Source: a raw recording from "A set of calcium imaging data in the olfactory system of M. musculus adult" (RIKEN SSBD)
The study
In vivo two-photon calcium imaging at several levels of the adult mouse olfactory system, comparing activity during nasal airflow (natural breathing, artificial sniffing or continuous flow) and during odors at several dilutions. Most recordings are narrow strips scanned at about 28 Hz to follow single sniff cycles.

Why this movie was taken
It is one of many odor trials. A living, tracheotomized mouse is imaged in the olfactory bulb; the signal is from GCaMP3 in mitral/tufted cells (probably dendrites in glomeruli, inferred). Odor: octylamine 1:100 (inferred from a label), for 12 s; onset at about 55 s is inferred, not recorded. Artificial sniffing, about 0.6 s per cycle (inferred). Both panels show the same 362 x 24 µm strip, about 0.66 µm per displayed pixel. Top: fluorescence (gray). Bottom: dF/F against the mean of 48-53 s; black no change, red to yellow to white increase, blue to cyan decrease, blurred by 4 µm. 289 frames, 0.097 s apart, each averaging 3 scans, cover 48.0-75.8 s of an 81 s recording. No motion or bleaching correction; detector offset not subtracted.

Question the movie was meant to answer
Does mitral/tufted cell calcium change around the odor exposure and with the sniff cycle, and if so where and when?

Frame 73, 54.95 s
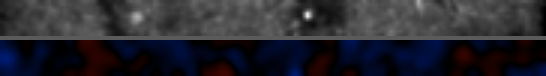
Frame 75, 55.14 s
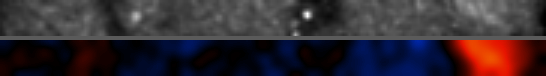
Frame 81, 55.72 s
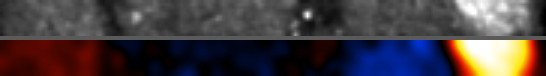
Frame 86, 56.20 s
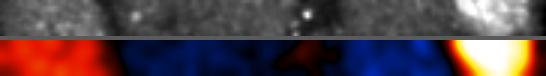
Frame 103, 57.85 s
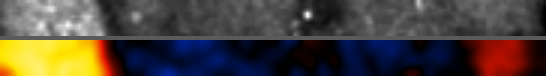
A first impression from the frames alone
One glomerulus goes from sniff-paced to silenced to strongly excited by the same odor. Frames: neuropil that followed each sniff before odor sinks below baseline while the far-end tufts fire (55.7-57.1 s). It starts to recover from about 57.1 s and loads strongly from 58.5 s over nearly the same area. The notes report the same sequence in three other octylamine trials. Knowledge: suppression and excitation of mitral/tufted cells by odors are both known. Inference: a late sign reversal about 3-4 s after the neighbour's onset, within one glomerulus's tufts and during constant odor, is less expected. It could be release from the neighbour's lateral inhibition, slow recruitment of low-affinity receptors, odor-evoked loss of airflow-driven input followed by odor drive, or different cell classes dominating each phase.

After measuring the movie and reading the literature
Odor first silences, then strongly excites one glomerulus
In four of four trials of one odor in one field, the same small patch of a mouse's smell center first fell below its resting activity and lost most of its sniff rhythm for about two to three seconds, then roughly doubled its brightness; why is untested.

First, what could not be tested. No blank air, other dilution, other odor or other field was available, and stimulus times are inferred. No sensory-input or cell-resolved recording exists, so the cause is open.

The sequence itself is seen in 4 of 4 trials of one odor in one field. Before odor, the third glomerulus follows the sniff at about 1.65 Hz. As the far-end glomerulus fires, it drops 12-17% and its sniff rhythm shrinks, reaching noise in trial 18 only. In 8 to 12 of 12 frames per trial it lies below every earlier frame. It crosses baseline 2.1-3.4 s after far-end onset and reaches about +100%.

Some measurements weaken this. In trials 19 and 20 a 5-6% sag precedes onset; the remaining drop is 13-14%. Trial 18's mean only equals its deepest pre-odor trough. The middle region also goes from slightly low to slightly high, but only after about 67 s.

The same area carries both phases: 93-97% of pixels, with right edges agreeing within about 10 um; the left side gains a process in the gap that was never suppressed. Yet beyond baseline texture, the two patterns correlate only 0.04-0.55. One area is shown; the same cells are not.

Processing is an unlikely cause. Averaging three scans and a 4 um blur cannot create seconds-long changes of opposite sign; the gray panel, without that blur, shows both, with almost no clipping there. Shifts are under one displayed pixel. Undershoot would give negative coupling to the far end; it is positive. The 48-53 s reference was tested by re-baselining. The excerpt ends at 75.8 s, so the return to rest is not seen.

I favor a fast suppressive effect followed by slow excitation. Simple release from the far end fits trials 18-20 in timing but not trial 17, which recovers while the neighbor is still active. Against my own reading, excitation rises again after inferred odor offset in all four trials, so lingering odor or release from continuing inhibition must also be considered.

The nearest paper I opened, PMC8059884, already reports suppressive, biphasic and slowly rising glomerular inputs. What remains is a clear, repeatable ordered example. The probable source paper could not be read and may plot it; three close papers were also closed. Deciding tests: blank air and dilutions in this field, then sensory-axon calcium or glutamate in this glomerulus.

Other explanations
1. Release from the far-end glomerulus as sole cause (about 15%). For: in trials 18-20 baseline is crossed when the far end is down to about +0.1 to +0.2. Against: in trial 17 it is crossed with the far end still at about +0.7 to +0.9; release alone should restore baseline, not double fluorescence, unless it unmasks existing drive. n = 4 is too few to test locking.

2. Release from the left-end glomerulus: disfavored for the start of recovery, since it is near its peak then (+1.3 to +1.7). It falls during 60-63 s while the third is high, so a later contribution is not excluded.

3. Two glomeruli (about 10%). Against: 93-97% of pixels do both and right edges agree within about 10 um. For: weak partial texture match. Stacked glomeruli are not excluded by one thin plane.

4. Different cell classes dominating each phase (about 20%). The weak partial texture match in 3 of 4 trials fits this, but noise or uneven baseline expression could also lower it. Untested at cell level.

5. Loss of sniff-driven activity with no active inhibition. Depth is near the sniff trough in trial 18. Not excluded; it is one form of the favored reading.

6. Altered airflow at odor onset or offset (about 8%). The middle region dips at onset and steps up near 67 s in 4 of 4, which a field-wide input change could cause. Against as sole cause: the middle region stays near baseline during 60-66 s (+0.01 to +0.03) while the third glomerulus is strongly excited. No blank or airflow record.

7. Optical, motion or display artefact (<3%): checks.

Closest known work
PMC8059884 (opened, passages), the nearest I opened. Same: two-photon imaging of mouse bulb glomeruli, with suppressive (7.2%) and biphasic (3.5% of 748 glomerulus-odor pairs) glutamate responses, slowly increasing responses, and calcium suppression usually matching glutamate. Different: glutamate mainly, 2-8 s odors, and no passage I read gives suppression followed by strong lasting excitation. What is left as new is only this ordered, repeatable example, over a longer odor.

PMC7335155 (opened, passages): antagonism and inhibitory responses in sensory neurons, a possible peripheral source; no such sequence found.

PMC4672005 (opened, passages): 26% of concentration-response sets initially inhibitory, in spikes of awake mice; not glomeruli.

PMC7378796 (opened, passages): sniff-locked baseline activity; no reversal found.

PMC3610170, PMC8275716, PMC8127944, opened, passages: no match found.

Not accessible: PMC3761593, PMC6474342, PMC5830510. By title these are close and may contain it.

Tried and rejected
Drift (up to 0.75 displayed pixel) and repeated frames: a check. Saturation and black clipping in the third glomerulus: at most 0.2% and zero; far-end peaks are clipped in up to 6% of pixels, so their size is a lower bound. Detector undershoot: residual correlations are positive, not negative. Bleaching: opposite in sign to the excitation. Re-baselining just before onset shrinks the drop in trials 19 and 20 but keeps it. Side-by-side glomeruli: checks. An earlier idea that excitation is simply odor-driven is weakened by its rise after ~67 s. Sniff phase was not compared: no airflow record.

